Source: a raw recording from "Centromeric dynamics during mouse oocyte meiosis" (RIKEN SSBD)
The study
Confocal time-lapses of mouse oocytes in meiosis, on SUMO, PIAS ligases, Sgo2 and PP2A at centromeres, and on centromeric cohesion.

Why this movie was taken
It is one of a set of recordings of oocytes expressing tagged SUMO2 or SUMO3, in conjugatable (gg) or non-conjugatable (ga) form, or UBC9, the SUMO-conjugating enzyme. By its folder name this oocyte expresses SUMO3 ga, a form that cannot be attached to target proteins, so it can be compared with the gg form. Green is the tagged SUMO; magenta is not named and is probably H2B-mCherry (chromosomes). It is one of two recordings in the session, probably consecutive parts. The stage at the first frame is not recorded. Each frame is a maximum projection of 10 planes 2.7 µm apart, so depth is lost. 112 frames, about 6.62 min apart, 0 to 734.4 min; 0.085 µm per pixel, 30 µm field. Eight frames are missing and black. Whole-field jumps are probably microscope re-centring. Contrast is fixed per channel for this movie alone, so a weak channel may show mostly background; bleaching is uncorrected.

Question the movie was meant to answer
Where is non-conjugatable SUMO3 in the oocyte relative to the chromosomes, and does this change over time?

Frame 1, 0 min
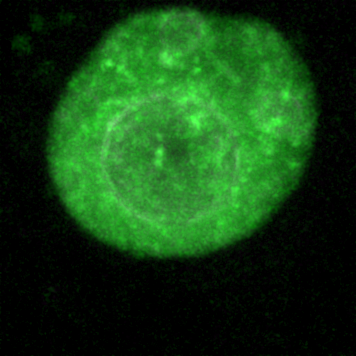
This oocyte is in prophase I arrest, with its germinal vesicle (the large nucleus) still intact. The 30 µm field holds little beyond that nucleus: the SUMO3-filled body is about 22 µm across, far smaller than a whole mouse oocyte of roughly 80 µm, so the dark surroundings are SUMO-poor cytoplasm. The tagged SUMO3 is concentrated in the nucleoplasm, with a sharp boundary that implies a closed envelope. Retention by nuclear binding partners or active import could maintain this.

Within the nucleus, the probable H2B signal rims a nucleolus about 11 µm wide and two smaller nucleolus-like bodies, each 3–4 µm wide, near the envelope. Histone signal also fills the nucleoplasm, and the main rim is only modestly brighter than it. That could mean a chromatin arrangement intermediate between the non-surrounded and surrounded nucleolus states, although free tagged histone and projection could also fill the background. In other work, non-surrounded oocytes break down the envelope less readily (PMC8082495).

SUMO3 is dimmer over the nucleolus, forms a faint rim along the chromatin ring, and gathers in dozens of brighter foci. Normally SUMO is joined to targets through its C-terminal diglycine, by UBC9 with help from ligases such as PIAS. The ga form cannot be joined, but should still bind SUMO-interacting motifs noncovalently, which may explain the foci and rim.

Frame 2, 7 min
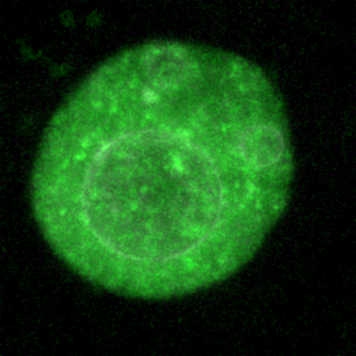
The oocyte is still arrested in prophase I. Its envelope continues to hold SUMO3 in the nucleus with a sharp boundary, and there is no sign of leakage or chromosome condensation. The whole nucleus shifts by about 3.5 µm, which re-centring could explain, but its outline also changes: the shallow indentation between two lobes has smoothed out. The envelope therefore seems flexible, probably pushed by cytoskeletal forces as in other mouse oocytes, although rotation under projection could also hide the notch.

The main chromatin ring keeps its size. The small body on one flank now shows a crisp chromatin rim about 3.5 µm wide where it was blurred before, so it has probably turned or moved into focus. With its counterpart elsewhere near the envelope, the nucleus holds at least three nucleolus-like bodies, one large and two small.

Several SUMO3 patches keep their places relative to the main ring, but the elongated one inside it is now only small spots. That could be exchange of noncovalently bound SUMO3 or movement between planes.

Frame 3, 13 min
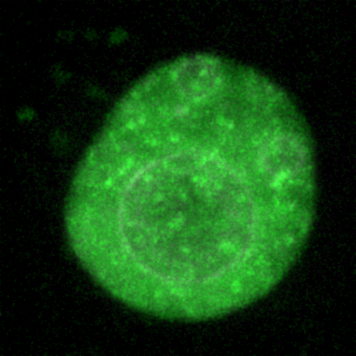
The oocyte remains arrested: its envelope still confines SUMO3 to the nucleus, and the chromatin ring keeps its roughly 11 µm width without condensing. Faint patches in the nearby cytoplasm move about 3 µm in step with the nucleus, so most of this displacement is re-centring or drift of the whole oocyte. Those patches could be small SUMO3 accumulations or autofluorescent organelles.

The nucleus itself is still deforming. The flank facing those patches has flattened, and the nucleus now narrows toward one small nucleolus-like body. The small bodies also shift by about 1 µm relative to the main ring, consistent with a slight turn or with cytoskeletal forces on a soft nucleus.

SUMO3 patches beside the ring largely persist, but the bright one inside it has faded and another has brightened beside a small body. Noncovalent exchange or focal change could explain both. A small spot carrying both SUMO3 and the probable histone signal persists, though dimmer, and may be a chromatin clump.

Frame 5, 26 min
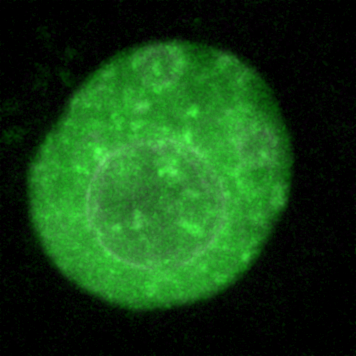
The oocyte is still in prophase I arrest: the envelope keeps SUMO3 in the nucleus with a sharp boundary, and the main chromatin ring holds its roughly 11 µm width without condensing.

The nucleus has become rounder, widening from about 21 to 22 µm as the narrowed end relaxes, with slight angles left on two flanks. This back-and-forth change fits a soft envelope pushed by cytoskeletal forces, with slight turning as an alternative. The small bodies barely move relative to the main ring, so internal organisation is largely preserved. The chromatin rim around the body near one flank sharpens and then blurs, most likely by passing through focus rather than dispersing.

SUMO3 patches turn over unevenly. One overlying the main ring brightens by 20 min and persists at 26 min, whereas the patch beside the small body fades. Persistence alongside such change suits noncovalent binding at lasting sites, although focus could alter brightness. The spot carrying both signals remains, supporting a stable chromatin clump. Along the main ring SUMO3 keeps its faint rim, slightly brighter than the adjoining nucleoplasm, so some of it may associate with perinucleolar chromatin without conjugation.

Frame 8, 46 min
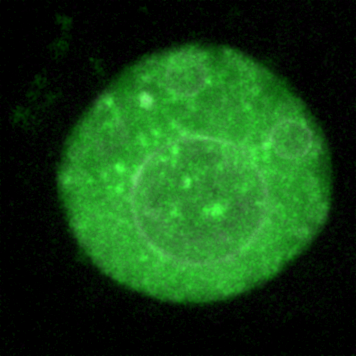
The oocyte is still in prophase I arrest. Its envelope holds SUMO3 in the nucleus with no leakage, and the chromatin ring stays about 11 µm wide without condensing, but the nuclear contents are rearranging.

The clump carrying both SUMO3 and the probable histone signal persists and moves about 3 µm relative to the ring, mostly after 33 min. Neighbouring SUMO3 patches, including those overlying the nucleolus, shift the same way, while the body near one flank hardly moves. This suggests a partial roll of the nucleus, probably driven by cytoskeletal forces, with some internal movement also possible. Rolling through the focal planes would also explain why the clump brightens in both channels, why that flank body's chromatin rim sharpens, and perhaps why a dim zone with a curved edge, possibly another small nucleolus, appears on the opposite flank.

The clump is therefore lasting but not fixed in place. Non-conjugatable SUMO3 remains mostly nucleoplasmic, with scattered foci and only a faint rim along the chromatin ring.

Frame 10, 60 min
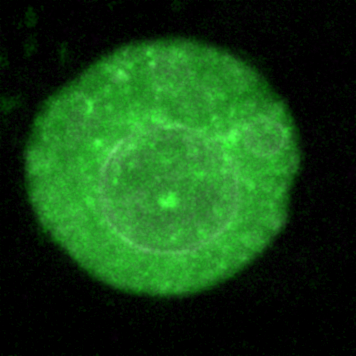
The oocyte is still in prophase I arrest an hour in. Its envelope keeps SUMO3 in the nucleus, and the chromatin ring stays about 11 µm wide without condensing. Most of the nucleus's displacement is matched by the cytoplasmic patches, so the field or the whole oocyte moved. The envelope does change shape: a corner and a flattened flank at 53 min give way to shallow dents on two other flanks by 60 min, as expected of a soft nucleus under shifting, probably cytoskeletal, forces.

The nuclear contents keep rearranging. The double-labelled clump moves about 1 µm farther from the ring, then dims in both channels by 60 min as the rims of two small bodies blur, which points to a change in focal depth rather than dispersal.

The largest SUMO3 patch over the nucleolus becomes more compact and shifts by about 1 µm, while smaller neighbours fade. It lacks obvious histone signal, so non-conjugatable SUMO3 may also gather at non-chromatin sites. A short stretch along the ring is enriched above the faint SUMO3 rim seen around the rest of it.

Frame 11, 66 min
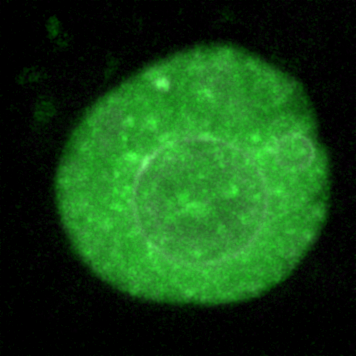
The oocyte is still in prophase I arrest: its envelope keeps SUMO3 in the nucleus, and the chromatin ring stays about 11 µm wide without condensing. The ring and the small nucleolus-like body near the flank shift together by about 2.7 µm, broadly in step with the cytoplasmic patches, so this is mostly whole-oocyte or field movement. The nucleus is also still being reshaped: the two dents of 60 min flatten or smooth out, while a shallow one forms beside that small body.

The double-labelled clump brightens again in both channels after moving about 1 µm relative to the ring. Its return supports the view that it had moved out of focus rather than dispersed.

The compact SUMO3 patch over the nucleolus is now dimmer and more spread out, with smaller patches nearby. Tilting, loosening of a noncovalent assembly, or exchange could explain this. The short enriched stretches along the ring persist above its faint overall rim, suggesting local binding sites on or beside chromatin.

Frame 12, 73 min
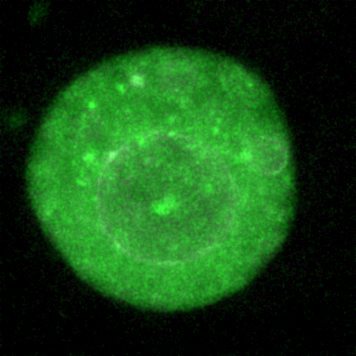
The oocyte is still in prophase I arrest. Its envelope keeps SUMO3 in the nucleus, and the chromatin ring holds its width without condensing. The nucleus has become nearly circular: the flattened flank bulges outward again and the dent beside the small nucleolus-like body is gone. Such quick recovery fits a soft envelope under fluctuating, probably cytoskeletal, forces better than the start of breakdown.

Inside, the double-labelled clump and the small body each shift by only about 1 µm relative to the ring. That body's chromatin rim sharpens, probably through a small tilt or change in focus.

The SUMO3 patch over the nucleolus is compact and bright again, so its spreading at 66 min was not lasting disassembly; tilt or reversible noncovalent clustering remains possible. Two small SUMO3 foci without obvious histone signal stand out near the clump, either newly gathered or brought into focus. The enriched stretch along the ring stays at the same site, which favours a stable local binding site.

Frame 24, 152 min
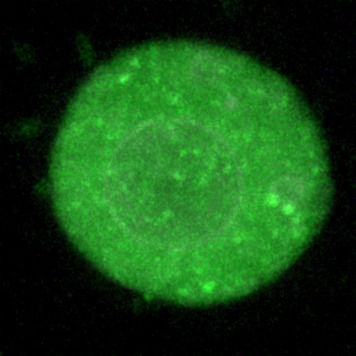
The oocyte stays in prophase I arrest past 2.5 hours: its envelope still confines SUMO3, and the main chromatin ring remains about 11 µm wide without condensing. Its nuclear contents, however, are turning. The double-labelled clump travels about 8 µm relative to the ring, mostly after 112 min, and dims as it goes. The small nucleolus-like body near the flank moves about 4 µm in the same rotational sense, with one brief reversal, and the other small body about 2 µm. Uneven travel suits a tilted roll seen in projection, probably cytoskeleton-driven, though independent chromatin movement could contribute.

The two small bodies are also shrinking. The flank body's chromatin rim narrows from about 3.1 to 2.6 µm between opposite sides, and the other's from about 3 to 2.4 µm, while the main ring does not shrink. Loss of nucleolar material to the nucleoplasm or to the large nucleolus could explain this; a change in depth alone would not shrink both steadily.

SUMO3 gathered beside the flank body resolves into two compact foci by 152 min, suggesting noncovalent binding at perinucleolar sites. Elsewhere its foci thin out and its faint rim on the main ring weakens, with the mean nuclear level unchanged, so SUMO3 is becoming more evenly dissolved rather than lost. The envelope remains soft but closed.

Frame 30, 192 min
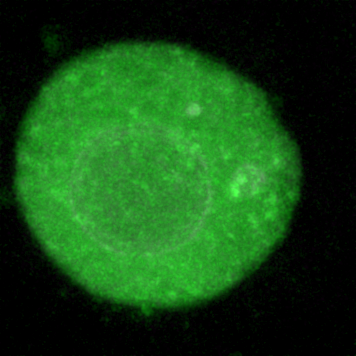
The oocyte is still in prophase I arrest past three hours, with SUMO3 confined to the nucleus and the main chromatin ring uncondensed. The roll that carried the double-labelled clump so far has largely stalled: relative to the ring, the clump ends within about 1 µm of where it began and the small nucleolus-like body near the flank shifts by about 2 µm. The clump brightens at 159 min, becomes faint from 172 to 185 min and returns by 192 min, so small movements in depth probably continue.

The other small body dwindles rather than just leaving focus: its chromatin rim narrows from about 2.4 to 1.7 µm between 152 and 172 min and is no longer clear after that, continuing its earlier shrinkage. Disassembly is likely, though its last traces may have left the imaged planes.

The two SUMO3 foci beside the flank body stay with it but change arrangement, appearing over it from 159 min and ending as a two-lobed patch on its ring-facing side. This co-travel strengthens the case for noncovalent tethering at perinucleolar sites; rolling of the body or focus mobility could explain the rearrangement. Other nuclear SUMO3 foci keep thinning out. The envelope repeatedly flattens along the flank nearest the clump but stays closed.

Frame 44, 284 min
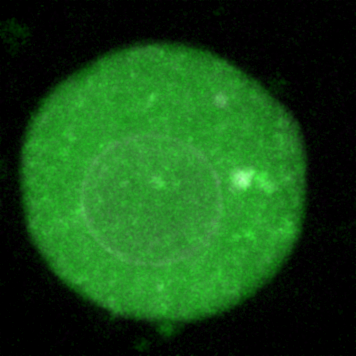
The oocyte remains in prophase I arrest past 4.7 hours, with SUMO3 still confined to the nucleus and the main chromatin ring about 11 µm wide. The marked change is that the small nucleolus-like body near the flank collapses. At 205 min its chromatin forms a clear rim around a SUMO3 patch, with an outer width of about 2.7 µm. It narrows step by step to about 2.4 µm at 232 min while still hollow, then fills in, and a compact clump under 2 µm across, bright for SUMO3 and the probable histone, lasts from 251 to 284 min. Stepwise shrinkage of a hollow rim is hard to explain by turning, so its chromatin has most likely closed in as the nucleolar core was lost. The unchanged main ring argues against nucleus-wide condensation.

A SUMO3-rich, histone-poor extension emerges on the clump's envelope-facing side, suggesting adjoining chromatin and non-chromatin sites where SUMO3 can gather without conjugation. Away from it, small SUMO3 foci have become sparse and the faint SUMO3 rim on the main ring is nearly gone, though the mean nuclear level is steady.

The older double-labelled clump drifts about 2 µm farther from the ring and ends dimmer, so internal movement continues.

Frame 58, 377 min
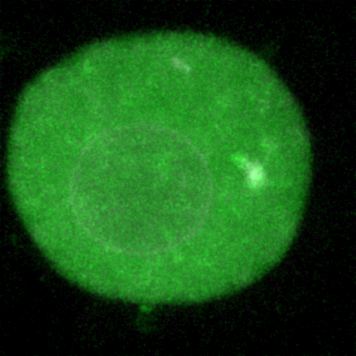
The oocyte remains in prophase I arrest past six hours: its envelope confines SUMO3 and the main chromatin ring stays uncondensed. The arrest is a delay in this oocyte rather than a block shared by its neighbours: other oocytes expressing the same construct in this session broke down their envelopes within 20–45 min of filming or had already done so. An inhibitor in shared medium is therefore unlikely; slow CDK1 activation or incomplete nuclear maturation is possible.

The compact clump near the flank never regains its hollow form as it moves about 2 µm farther from the ring, in steps by 298 min and again between 331 and 344 min, which supports lasting collapse of that small body. Its SUMO3-rich, histone-poor extension shrinks by 344 min, and one faces the ring by 377 min, so this side compartment has rotated or SUMO3 has regathered without conjugation. Small SUMO3 foci elsewhere are now few.

The older clump swings back and forth, then appears as a short rod, perhaps stretched or turned side-on. The nucleus rounds by 331 min, then becomes oval with a shallow dent, still a soft, closed compartment.

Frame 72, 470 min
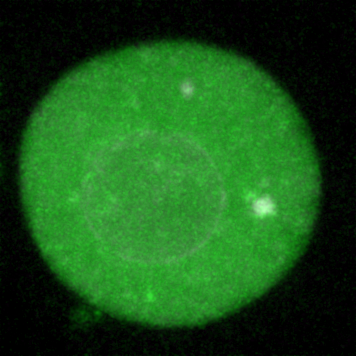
The oocyte is still in prophase I arrest at nearly eight hours, with SUMO3 confined to the nucleus and the chromatin ring uncondensed. What changes is orientation. Between 410 and 457 min the compact clump sweeps about 4 µm around the ring, and the older clump turns a shorter way in the same sense; both partly swing back by 470 min. A SUMO3-positive patch just outside the envelope travels about 6 µm in the first direction, so the whole oocyte, or the nucleus with its surrounding cytoplasm, probably turned, with some independent motion inside.

The older clump's rod separates into two foci about 2 µm apart at 404–410 min, merges by 423 min, splits again briefly to about 1.5 µm at 430 min and then looks single. It may therefore be two linked chromatin clumps whose spacing or orientation changes.

The compact clump stays dense. Its SUMO3-rich extension is lost by 423 min, and smaller patches reappear beside it from 437 min, consistent with noncovalent regathering or turning. The dented flank has rounded out.

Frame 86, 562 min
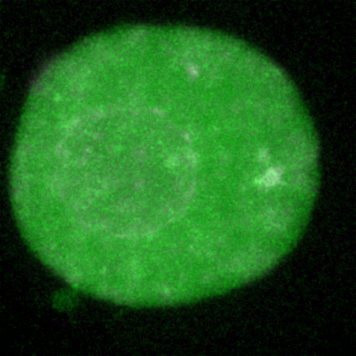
The oocyte keeps SUMO3 behind a closed envelope, but its chromatin has begun to reorganise. Over and around the nucleolus the histone signal grows mottled from about 509 min, with foci on the ring clear by 536 min and spreading by 562 min. SUMO3 hardly follows: it stays almost even until faint patches appear at 562 min. A steady build-up over nearly an hour favours early chromatin condensation over a passing change in depth. The ring keeps its size, and no condensed chromosomes are visible.

The compact clump moves about 3 µm farther from the ring's centre, stretches at 509–516 min, rounds up at 523 and 549 min, then looks looser and dimmer with a patch beside it. It may be opening up as this reorganisation starts. The older clump nearly fades at 503 min, then returns, probably by crossing focus.

The nucleus now measures about 27 by 25 µm, with an outline area about a third larger than at the start, so it has probably swollen or flattened.

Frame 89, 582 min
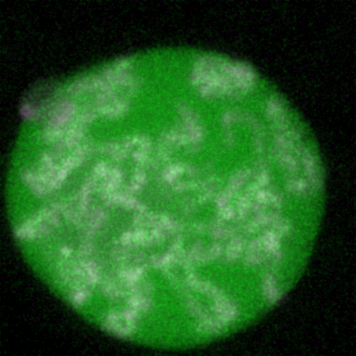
The oocyte now appears to be leaving prophase I arrest: its chromatin condenses into chromosome-like masses within about 20 min, while the envelope still confines SUMO3. Chromatin patches sharpen at 569 min. By 576 min only arcs of the perinucleolar ring remain, and by 582 min it is replaced by thick, folded bands and blocks, with cleared nucleoplasm between them. Rising CDK1 activity probably drives condensin-dependent compaction and nucleolar disassembly before envelope breakdown, as known in other oocytes. Bands form across the whole nucleus, several against the envelope, so much of the chromatin had been spread through the nucleoplasm rather than gathered on the ring.

SUMO3 follows the condensing chromatin: it becomes about 30% brighter on the bands than in the gaps by 582 min, against about 12% before, and the gaps dim slightly. Conjugation may thus not be needed for chromatin association; noncovalent binding is likely. The flank clump elongates, then loses its identity among the bands.

A small histone-bright spot sits at a SUMO3-poor bulge of the nuclear edge from 569 min. It could be chromatin pushing into an envelope bleb or cytoplasmic material.

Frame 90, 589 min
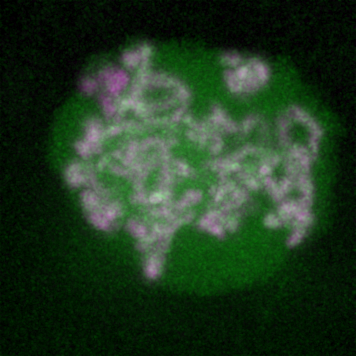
The oocyte is now going through germinal vesicle breakdown. Its envelope has lost its seal since 582 min: SUMO3 in the nucleoplasm falls sharply, the nuclear edge blurs, and a faint SUMO3 signal appears in the cytoplasm, strongest on the flank where chromatin now juts out. CDK1-driven disassembly of pores and lamina probably lets free SUMO3 dilute into the much larger cytoplasm, as in other oocytes. A pool still lingers between chromosomes, so mixing is incomplete.

Chromatin compacts into sharper, knobbly clumps and loops, and its span shrinks from about 26 to 22 µm, perhaps pulled inward by actin or early microtubules. SUMO3 remains on most of it as the nucleoplasm dims, with one small bright focus, supporting chromatin association without conjugation.

A histone-bright cluster beside the earlier SUMO3-poor bulge carries little SUMO3. If it is chromatin, it argues against simple bleed-through, and that bulge may mark an early rupture site; cytoplasmic material remains possible.

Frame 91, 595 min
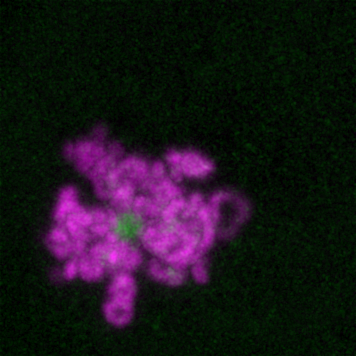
Germinal vesicle breakdown is now essentially complete: within one frame SUMO3 has emptied from between the chromosomes, no nuclear edge remains, and the surroundings are uniformly dim. A nucleus about 26 µm wide opening into an 80 µm oocyte would dilute free SUMO3 roughly 30-fold, so mixing alone could explain the loss, without degradation.

The chromosomes lose most of their SUMO3 too, but keep about three times the level of the cleared cytoplasm over most of their area. With no nucleoplasm left to overlap them, this residue must sit on or between the chromosomes, so part of the earlier association was real, though probably loose and noncovalent. Its unevenness, with strong histone signal beside little SUMO3, argues against bleed-through. The SUMO3-poor cluster at 589 min was thus probably chromatin exposed early at the rupture.

One round, histone-poor SUMO3 body about 2 µm wide persists among the chromosomes. A nucleolar remnant is likely, because two other oocytes of this session with the same construct retain SUMO3 inside their dissolving nucleoli at this stage; a separate noncovalent condensate remains possible.

Chromosomes draw together, their span falling from about 22 to 17 µm, probably through actin or early microtubules; loops and rods could be individual bivalents.

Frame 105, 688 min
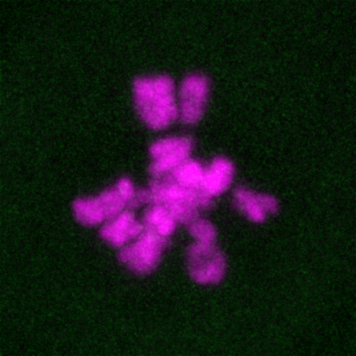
The oocyte is now in prometaphase I: its chromosomes shorten, thicken and separate into distinct blocks and rods, probably individual bivalents, but form no metaphase plate by 688 min. Condensin-driven compaction continues, and the open chromatin loop of 595 min thickens by 609 min and is no longer recognisable by 629 min. Chromosomes spread outward first, their span widening from about 17 to 22 µm between 595 and 642 min, then draw back to about 19 µm. Several bivalents point outward from a central cluster, as expected if microtubules, unlabelled here, push chromosome arms while kinetochores still lack stable attachments. Change is slower after 642 min.

SUMO3 leaves the chromosomes in two phases. Most of the residue of 595 min is gone by 602 min, then a faint haze, about a third above the nearby cytoplasm at 609 min, declines until none is distinguishable by about 690 min, as expected of loosely held protein. The round SUMO3 body shrinks and dims by 609 min and is gone by 629 min, so it probably dissolved, although loss from focus is possible. Cytoplasmic SUMO3 meanwhile rises, perhaps through continued expression, and no consistent centromeric foci appear. Lasting chromosomal enrichment therefore seems to need conjugation; the gg form would test this.

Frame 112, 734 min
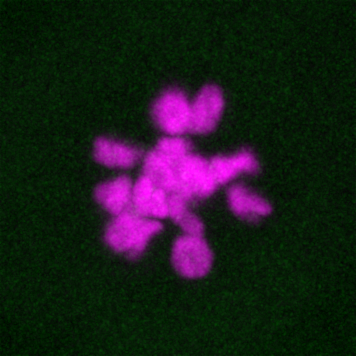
The oocyte is still in prometaphase I about 140 min after envelope breakdown, and its chromosomes are being drawn into a more compact, radial arrangement without yet forming a clear metaphase plate. Their span falls from about 18 to 16–17 µm. By 715 min the inner bivalents have packed into a mass where individual chromosomes are hard to separate; a dim centre seen then does not last.

After 701 min one peripheral rod separates from its neighbours and swings about 4 µm around the cluster, ending roughly end-on to it. Two adjacent bivalents close their gap by 728 min, and another arm reaches farther outward. Such different paths imply forces on individual chromosomes, probably microtubules and motors. Arms pointing outward could reflect the chromosome belt known from mouse oocytes, viewed near the spindle axis.

Non-conjugatable SUMO3 stays dim and diffuse, with no visible chromosomal or centromeric foci, so this reorganisation does not recruit it detectably.

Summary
The oocyte keeps non-conjugatable SUMO3 in its germinal vesicle until the envelope fails. From 0 to about 500 min it stays in prophase I arrest, although other oocytes of the session with the same construct broke down within 20–45 min of filming or had already done so; this oocyte is late, not held by a shared inhibitor. Its nucleolus, about 11 µm wide, keeps a thin chromatin rim while the soft nucleus deforms and its contents turn. Two small nucleolus-like bodies shrink from about 3.5 µm: one dwindles out of view by 180 min, the other collapses into a compact chromatin clump by 251 min. SUMO3 foci and a faint SUMO3 rim on the ring fade over five hours. Histone mottling builds from about 509 min, and at 569–582 min chromatin condenses into thick bands inside a closed envelope, probably as CDK1 activity rises. The envelope leaks by 589 min, and by 595 min SUMO3 has mostly left, as expected from dilution into a larger cytoplasm. Chromosomes first spread, then draw into a radial prometaphase I cluster by 734 min, probably moved by unlabelled microtubules. No clear metaphase plate or segregation is seen.

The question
Largely answered for this oocyte. Non-conjugatable SUMO3 first fills the nucleoplasm, with about 70 detectable foci and a faint rim on the chromatin ring. By about 380 min few foci remain, at an unchanged mean level, so it becomes more evenly dissolved. On condensing chromatin it is about 30% brighter than in the gaps at 582 min. At 595 min, with free SUMO3 gone, chromosomes still hold about three times the cytoplasmic level; this falls to about a third above it by 609 min and is indistinguishable by about 690 min. Association is therefore real but transient, and no consistent centromeric foci appear. The drop within about 13 min is too abrupt for gradual bleaching. A gg oocyte of the session shows more chromosomal SUMO3 foci early in its recording than a ga oocyte past breakdown, consistent with conjugation holding SUMO on chromosomes, but stages are unmatched, brightness scales differ and each is one cell. Centromeres are unmarked.

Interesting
1. The nucleus widens from about 22 µm at 0 min to 24 µm at 192 min and 27 µm at 582 min, its outline area growing by about 40%. This could be swelling through continued import, perhaps including the expressed proteins, or flattening. The wider outline is fairly certain, a volume gain less so. Finer z-stacks, with uninjected and import-inhibited controls, would test it.

2. The two small nucleolus-like bodies shrink while the large one persists. Their material may dissolve or pass to the large nucleolus, as droplets coarsen; the shrinkage is fairly certain, the cause a guess. A round, histone-poor SUMO3 body also outlasts the envelope at 595 min, and two other ga oocytes retain SUMO3 in dissolving nucleoli, so it is probably a nucleolar remnant. Nucleolar markers, photobleaching recovery and a SUMO3 mutant in the motif-binding groove would help.

3. A histone-bright spot sits at a SUMO3-poor bulge from 569 min, before leakage is evident, and a histone-bright cluster lies there at 589 min. Condensing chromatin could mark or promote a local rupture site, though cytoplasmic material is possible. My confidence is low from one oocyte. Faster imaging with lamin or pore markers and a large dextran, with condensin inhibited, would test it.

